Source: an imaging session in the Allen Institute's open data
# A small group of inhibitory cells keeps to the film when the mouse runs

When this mouse started to run, nearly all the inhibitory cells imaged in its primary visual cortex became more active together. Even a twitch that moved the wheel by a millimetre came with a widespread rise. For most of these cells, what the animal was doing set the level of activity, and the film on the screen added a smaller pattern on top.

About one cell in thirteen behaved differently. These 32 cells lay mostly in the deeper planes, scattered among the others, and they kept time with one another. They followed the film unusually faithfully, and their calcium signals ran about 90 ms late. Running barely changed their average response. When a film that had been playing for 27 minutes gave way to other footage, they dropped while most other cells did not. They resemble somatostatin interneurons, although nothing in this recording establishes their molecular identity.

## The circuit and the experiment

Cortical inhibition comes from several families of cells. Parvalbumin (PV) cells inhibit the cell bodies of excitatory neurons and act quickly. Somatostatin (SST) cells mainly inhibit dendrites. Cells containing vasoactive intestinal peptide (VIP) mainly inhibit other interneurons, especially SST cells. Neurogliaform cells and their relatives supply slow inhibition and are common in layer 1. Which of these is active shapes which inputs an excitatory cell can respond to.

Here all inhibitory families were targeted with the same calcium indicator, jGCaMP8s, in one female mouse aged four and a half months. Eight planes, each 400 µm square, were imaged 9.5 times a second at depths from 40 to 320 µm. They span roughly layer 1 to the bottom of layer 2/3. Of 589 cell bodies, 414 gave clear signals and were not suspected duplicates. Three quarters of them slowly brightened or dimmed, probably as the focus drifted, and this trend was removed.

The session belongs to the passive stage of a learning study, with no task or reward. The head-fixed mouse watched 26 minutes of films shown once each, then one 81-second film 20 times in a row, then 24 more minutes of films shown once. It ran on a wheel 12% of the time, typically at 7 cm/s. The cells' responses showed that the logged film times were two seconds early, and times here allow for this.

Activity is given as a percentage of each cell's resting signal. That signal includes detector background, so true fluorescence changes are nearly twice as large in the upper four planes and about 15% larger in the lower four. "Rest" means at least ten seconds away from any running. "Reliability" is the correlation between a cell's response to one showing and its average response to the others, at rest.

Of the 414 cells, 408 followed the repeated film better than chance, with a median reliability of 0.48. One second of their joint activity identified the correct second of a held-out showing 92% of the time, where guessing gives about 1%. The same readout, which discounts fluctuations the cells share, was still 83% correct during running.

## 1. Thirty-two cells keep time with one another

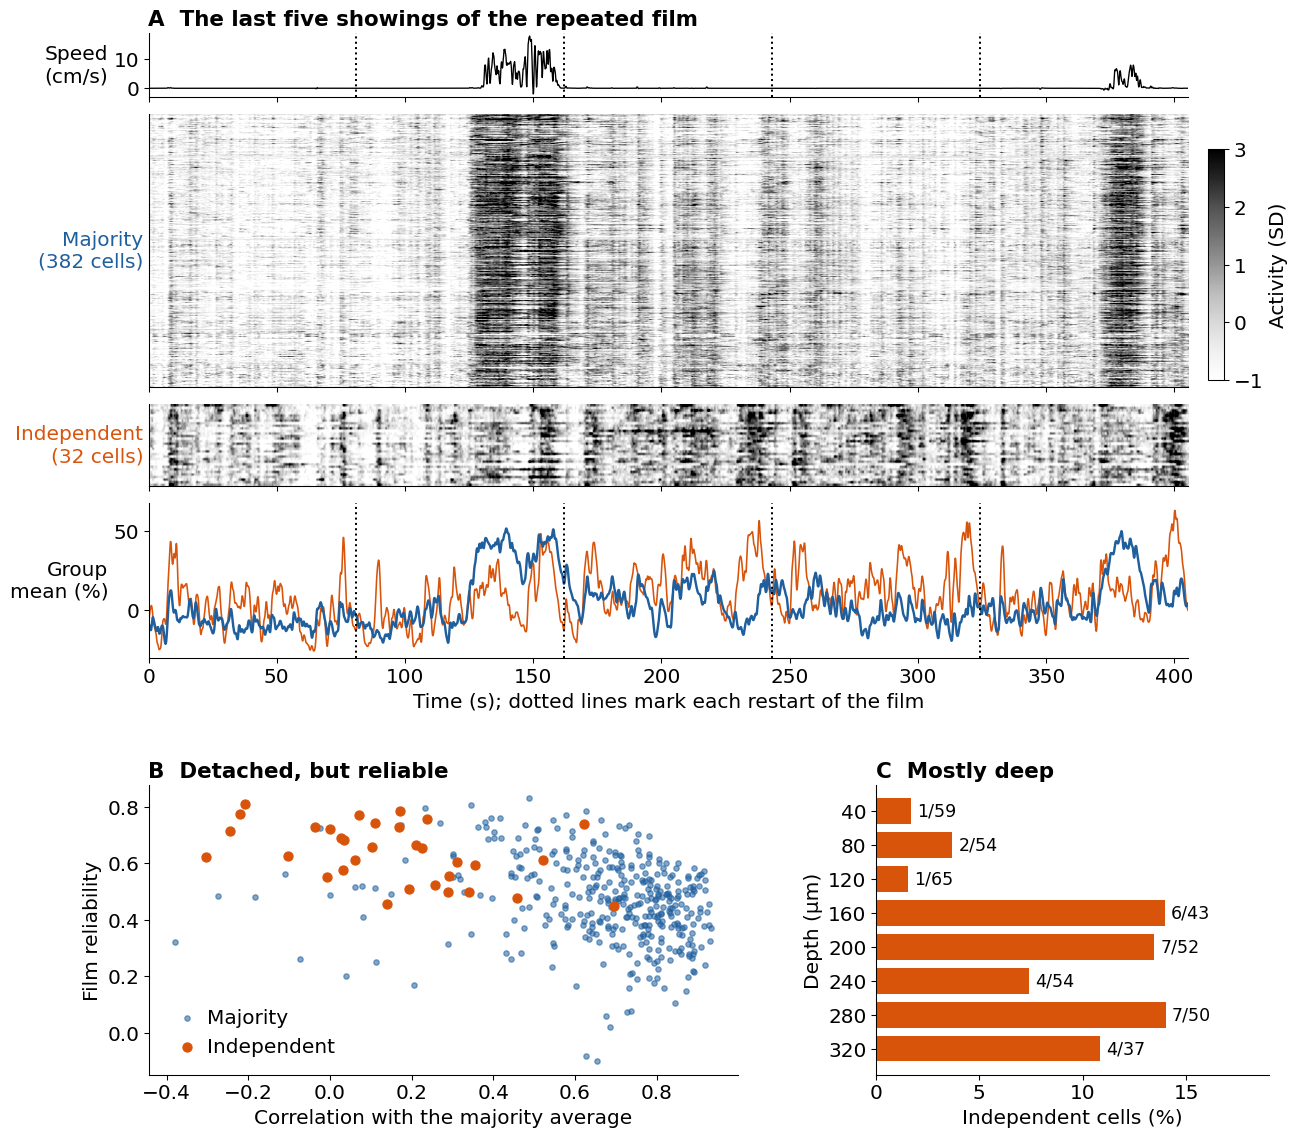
Most inhibitory cells rose and fell together, as the vertical bands in panel A show. One shared pattern accounted for 42% of the variance in the population. Within this majority of 382 cells, differences were graded and boundaries were unstable.

One group stood apart, though without a sharp border, and I will call its members the independent cells. They were picked out by their shared fluctuations during the films shown once, so the repeated film gives a separate test of their properties. Between 28 and 32 of them fell together again when only the opening or only the closing films were considered.

During the repeated film, a typical majority cell correlated at 0.72 with the majority's average. A typical independent cell correlated at 0.15 (panel B). Yet the independent cells were well coordinated among themselves. At rest, two of them more than 250 µm apart correlated at 0.36, whereas an independent cell and a majority cell less than 60 µm apart correlated at only 0.16. Shared taste in film scenes was not the whole reason. With the average film response removed, correlations were 0.34 within the group and 0.14 across its border.

These contrasts depend on subtracting light from the neuropil, the mesh of labelled axons and dendrites around each cell. With that light left in, the distant pairs and the mixed neighbours correlated about equally (0.49 and 0.47). But majority cells matched for depth and brightness behaved like the rest of the majority, so subtraction is unlikely to have created the group.

The independent cells made up 2% of cells at 40–120 µm and 12% at 160–320 µm (panel C). They formed no patch within the field of view and were ordinary in size and brightness.

Cells that are scattered but coordinated probably share a source of input, or are coupled to one another, according to their type. Other work has found that PV and VIP cells in this area are each highly synchronised, while a subset of SST cells is uncoupled from the local network (Knoblich and colleagues, 2019, Nature Communications). The match is imperfect, because those uncoupled SST cells were also uncorrelated with each other.

## 2. Running lifts the majority and hardly moves the independent group

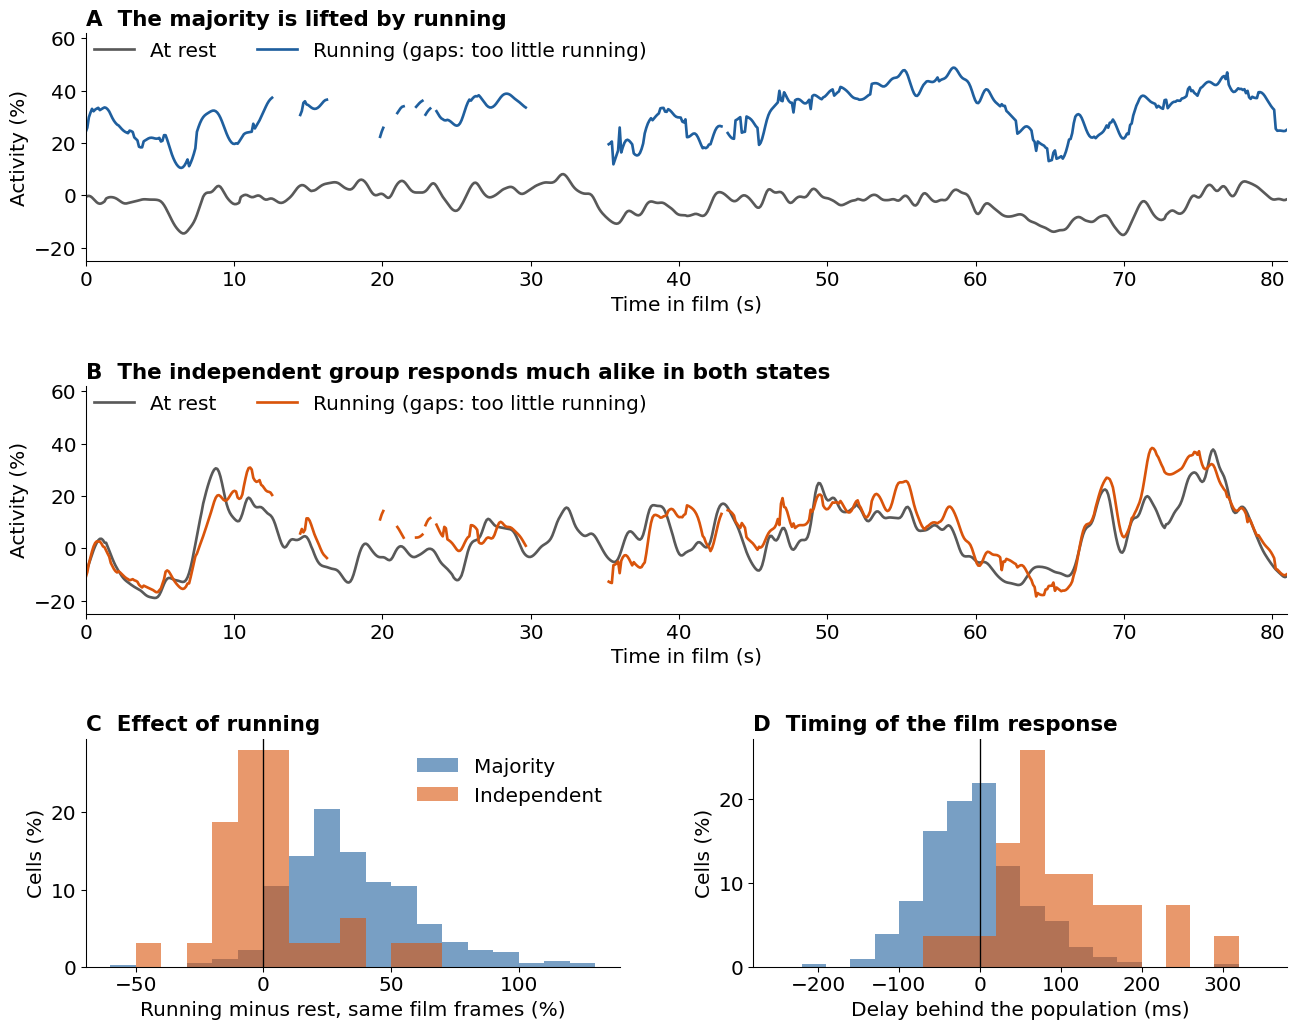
Running significantly raised activity in 351 of the 382 majority cells. On identical film frames, the median majority cell was 30 percentage points more active during running than at rest. In the majority's average, the lift was about twice the usual swing between quiet and busy moments of the film (panel A). It was mostly an added offset, although about a hundred strongly visual cells also enlarged their film response 1.6-fold.

The median independent cell changed by less than one point. The group's response during running nearly retraced its response at rest (panel B), with a correlation of 0.82 and an amplitude ratio of 0.98 (95% interval 0.85–1.11), from about four minutes of running. This steadiness belongs to the group more than to each member. Ten of the cells fell by more than five points and nine rose by more than five (panel C).

Suppression by running was rare. Only 14 of the 414 cells showed it significantly. Thirteen of those lay at 160 µm or deeper, and seven were independent cells.

The neuropil also brightens during running. Over the whole session, one uniform neuropil correction for all cells gave running effects of 3 points in the independent cells and 23 in the majority. With no correction they were 8 and 16, and only two of the 14 suppressed cells still fell. The difference between the groups is therefore more secure than the suppression of any one cell.

The majority's behaviour agrees with the finding that running raises activity in PV, SST and VIP cells alike during visual stimulation (Pakan and colleagues, 2016, eLife). Finer subtypes are known to differ. Some SST subtypes prefer running and others prefer quiet states, and across interneurons such preferences track the receptors they carry for acetylcholine (Bugeon and colleagues, 2022, Nature). My guess is that the independent cells receive extra excitation during running along with extra inhibition from VIP cells, and that the two roughly cancel.

## 3. The independent cells report the film faithfully, and late

The independent cells had a median reliability of 0.64, against 0.48 in the majority. At rest, the film explained 46% of the variance in their average activity and only 16% of the majority's. On their own, the 32 cells identified the correct second of the film 70% of the time. Random sets of 32 majority cells managed 57%, and 95% of such sets scored between 50% and 65%.

They had no monopoly on this information. Sets of 32 strongly visual majority cells scored about 64%, and the whole majority 91%. During running the independent cells' score fell to 37%, against 25% for random sets, so the pattern across them does change with state even though their average holds.

Inhibitory cells also responded in a consistent order (panel D above). Among 360 cells with clear, fast film responses, nine in ten fell between about 100 ms ahead of the population and 130 ms behind it. The order correlated at 0.78 between odd and even showings, and at 0.76 between the repeated film and the other films. Depth predicted little of it.

The independent cells came near the end, about 90 ms behind the typical majority cell. The group trailed in all 15 showings that were spent mostly at rest. Without neuropil correction the gap was about 45 ms. They also trailed by 90 ms in fluctuations not locked to the film, so the lateness is not specific to vision.

SST cells are known to deliver delayed inhibition because the excitatory synapses onto them strengthen during a train of spikes (see Stachniak and colleagues, 2023, Journal of Neuroscience, on touch cortex). That would produce a late response favouring sustained drive. However, the delay here is about one imaging frame, and slower calcium handling in these cells could produce it without any delay in spiking.

## 4. Almost every cell rises with a one-millimetre twitch

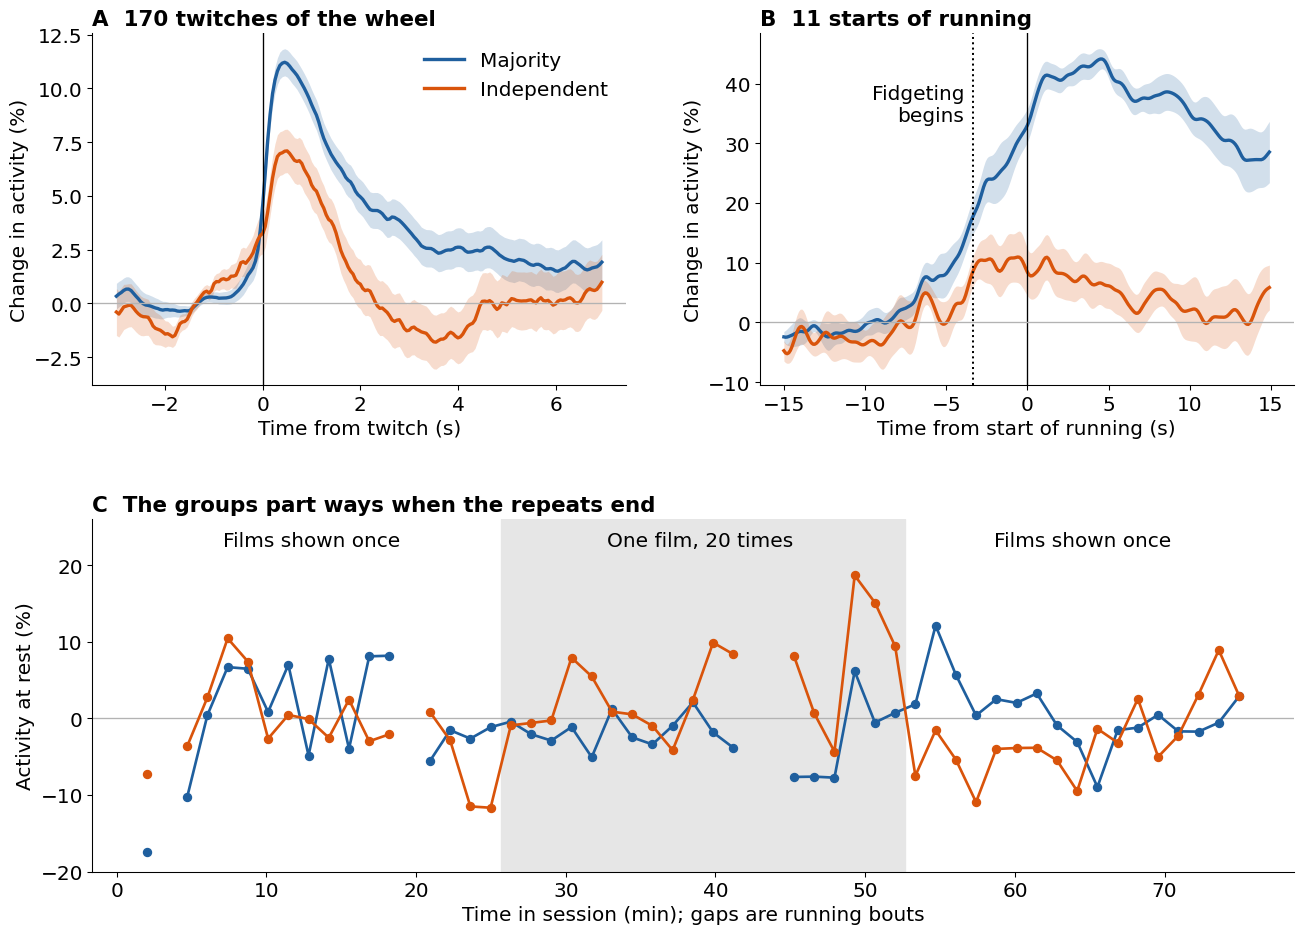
The resting mouse made 170 isolated twitches, which typically lasted 0.3 s and moved the wheel by 1.3 mm. Averaged over these, activity rose significantly in 399 of the 414 cells and fell in two. The majority peaked 11 points above baseline after about half a second and had fallen halfway back by 1.8 s (panel A; shading is the standard error). A barely measurable turn of the wheel thus came with about a quarter of the rise seen at the start of a run. Cells that responded more to twitches also responded more to running (rank correlation 0.53).

The independent cells were not exempt. Twenty-five of them responded, and the group peaked at 7 points, though part of this reflected film scenes that coincided with twitches. They rose about 10 points around the start of a run, but lacked the majority's large, sustained rise (panel B).

At first sight the majority seemed to predict running. Across 11 starts from long rest, it reached half its eventual rise a median of 2.7 s before the mouse set off. But the mouse began to fidget a median of 3.4 s before setting off (dotted line), and sometimes much earlier. Before each start's first fidget, the rise was uneven and averaged only a tenth to a quarter of its eventual size. Most of the apparent anticipation accompanied small movements already under way. When running stopped, the majority fell halfway back in 1.7 s.

Movement of the brain under the microscope is an unlikely explanation. The response outlasted the twitch severalfold. Cells that were slowly drifting into focus and cells drifting out of it, which a vertical jolt should affect in opposite ways, both brightened, by 11 and 9 points.

The probable cause is a widely broadcast signal of arousal or movement, carried by acetylcholine or by inputs from other brain regions. No pupil measurement was available to separate arousal from movement. Either way, the inhibitory circuit changes state well below the speed usually counted as running.

## 5. The independent cells drop when the repeated film ends

When other footage resumed, the independent cells' resting activity dropped by 15 points, comparing the seven minutes before the switch with the seven minutes after (panel C above). Thirty of the 32 cells fell, and the group's largest such drop elsewhere was 7 points. The drop was abrupt, it appeared with or without correction for slow drift, and the neuropil around these cells did not share it.

Over the same interval the majority rose by 6 points, but this cannot be credited to the switch. Its rise began four minutes earlier, with a bout of running, and the mouse twitched about twice as often after the switch as before. Allowing for those movements removed about 40% of the majority's rise and left the independent cells' drop almost intact.

It is tempting to read the drop as the loss of a familiarity signal. In layer 4 of the same area, SST cells become more active as a grating grows familiar over days, while PV cells disengage, and a new grating reverses both (Hayden and colleagues, 2021, Journal of Neuroscience).

Here, however, there was no steady build-up. The independent cells gained 7 points between the first five and the last five showings, or 2 without drift correction, but the whole gain came in the last three, after that same bout of running. They had also stepped up by 10 points when the repeats began, which suggests that this particular film simply suited them. With only one switch back, film content and familiarity cannot be separated.

## 6. Depth matters more than sideways distance

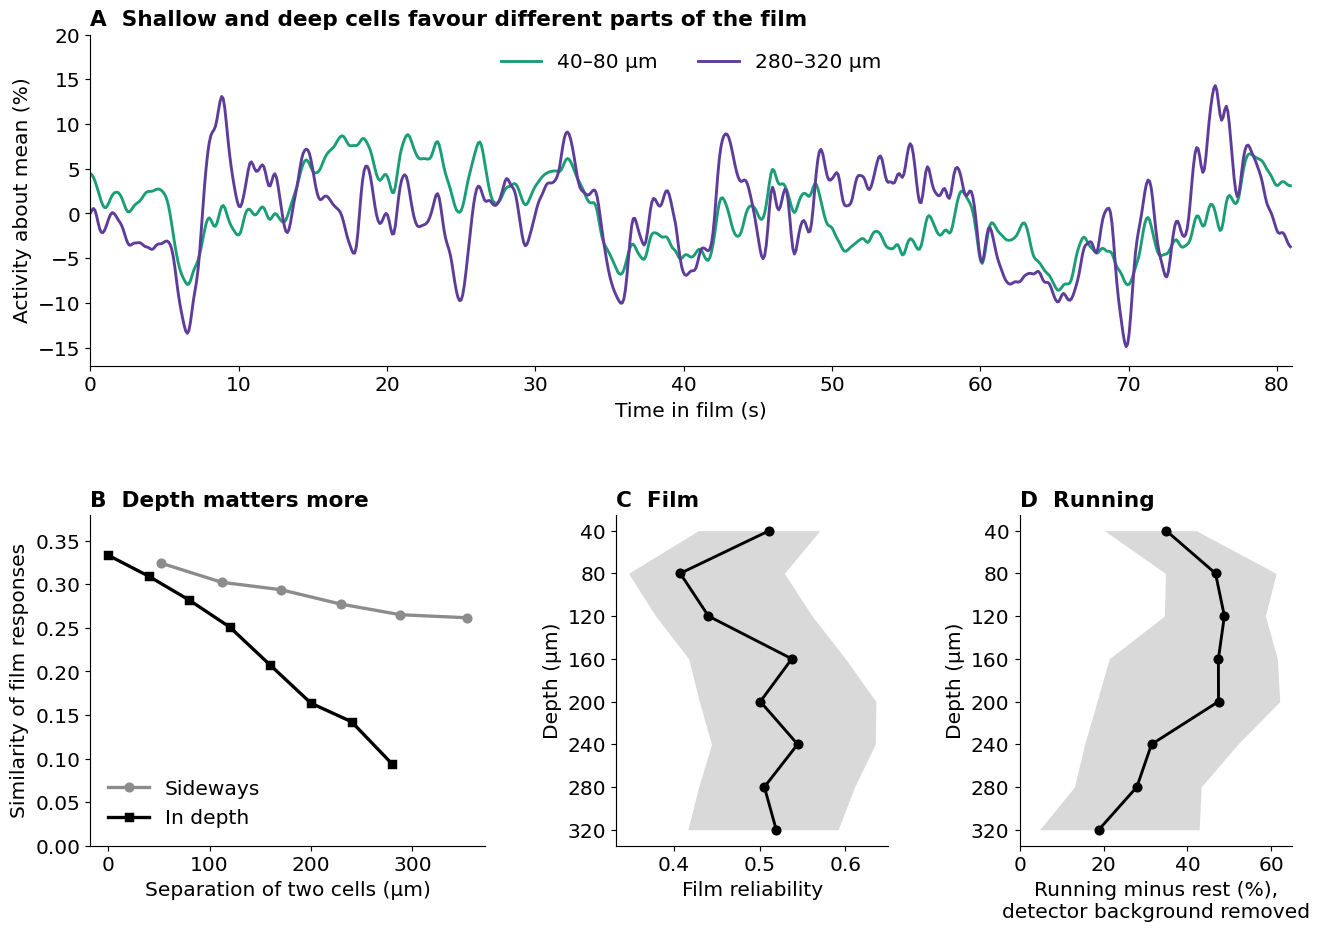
Some moments of the film quietened nearly everyone. In the quietest tenth of the film, 94% of cells were below their own average, and only five cells ran clearly against the population's time course. Between these shared lulls, however, shallow and deep cells favoured different passages (panel A). The average responses of the top two and bottom two planes correlated at only 0.43.

Neighbouring cells had film responses that correlated at 0.32. For pairs about 260 µm apart sideways, this fell only to 0.28. For pairs the same distance apart in depth, it fell to 0.12 (panel B). The pattern held without the independent cells and among cells whose brightness stayed stable. The neuropil showed little such contrast. Cells in the two deepest planes resembled even each other only weakly, at about 0.17, although a uniform neuropil correction raises this to 0.28.

Typical reliability changed little with depth, apart from a dip at 80–120 µm (panel C; lines are medians and shading covers the middle half of cells). Highly reliable cells, above 0.6, were about twice as common at 240–320 µm as at 40–120 µm: 27% against 13%, or 19% against 10% with noisy cells included. The effect of running weakened at depth (panel D). With detector background removed so that planes can be compared, it was 35 points at 40 µm, held near 47 from 80 to 200 µm and fell to 19 at 320 µm.

The likely reason is that cell types and their inputs are arranged in layers. Deeper interneurons lie closer to the visual input arriving through layer 4, and PV and SST cells are more common there. Superficial interneurons sit among long-range feedback and modulatory axons. Sideways, a few hundred micrometres covers only a modest part of the visual field, and interneurons that pool many excitatory neighbours should change little across it.

## What this suggests about the circuit

In this mouse, inhibition in upper visual cortex had at least two components. A large one moved with the animal, from twitch to run, and carried the film on top of that changing level. A small, deeper one tracked the film slightly later and kept nearly the same average response whether the mouse ran or rested. If calcium reflects their output, the mixture of inhibition shifts towards the first component whenever the animal runs.

Depth, delay and weak coupling make a subtype of SST cell my best guess for the second component. It is unlikely to be the whole SST family, many of whose members are excited by running. This is one session in one animal, with no excitatory cells recorded and the film images unavailable, so neither the features that drive these cells nor their effect on their targets is known. The identification could be tested directly by measuring gene expression in the same 32 cells.

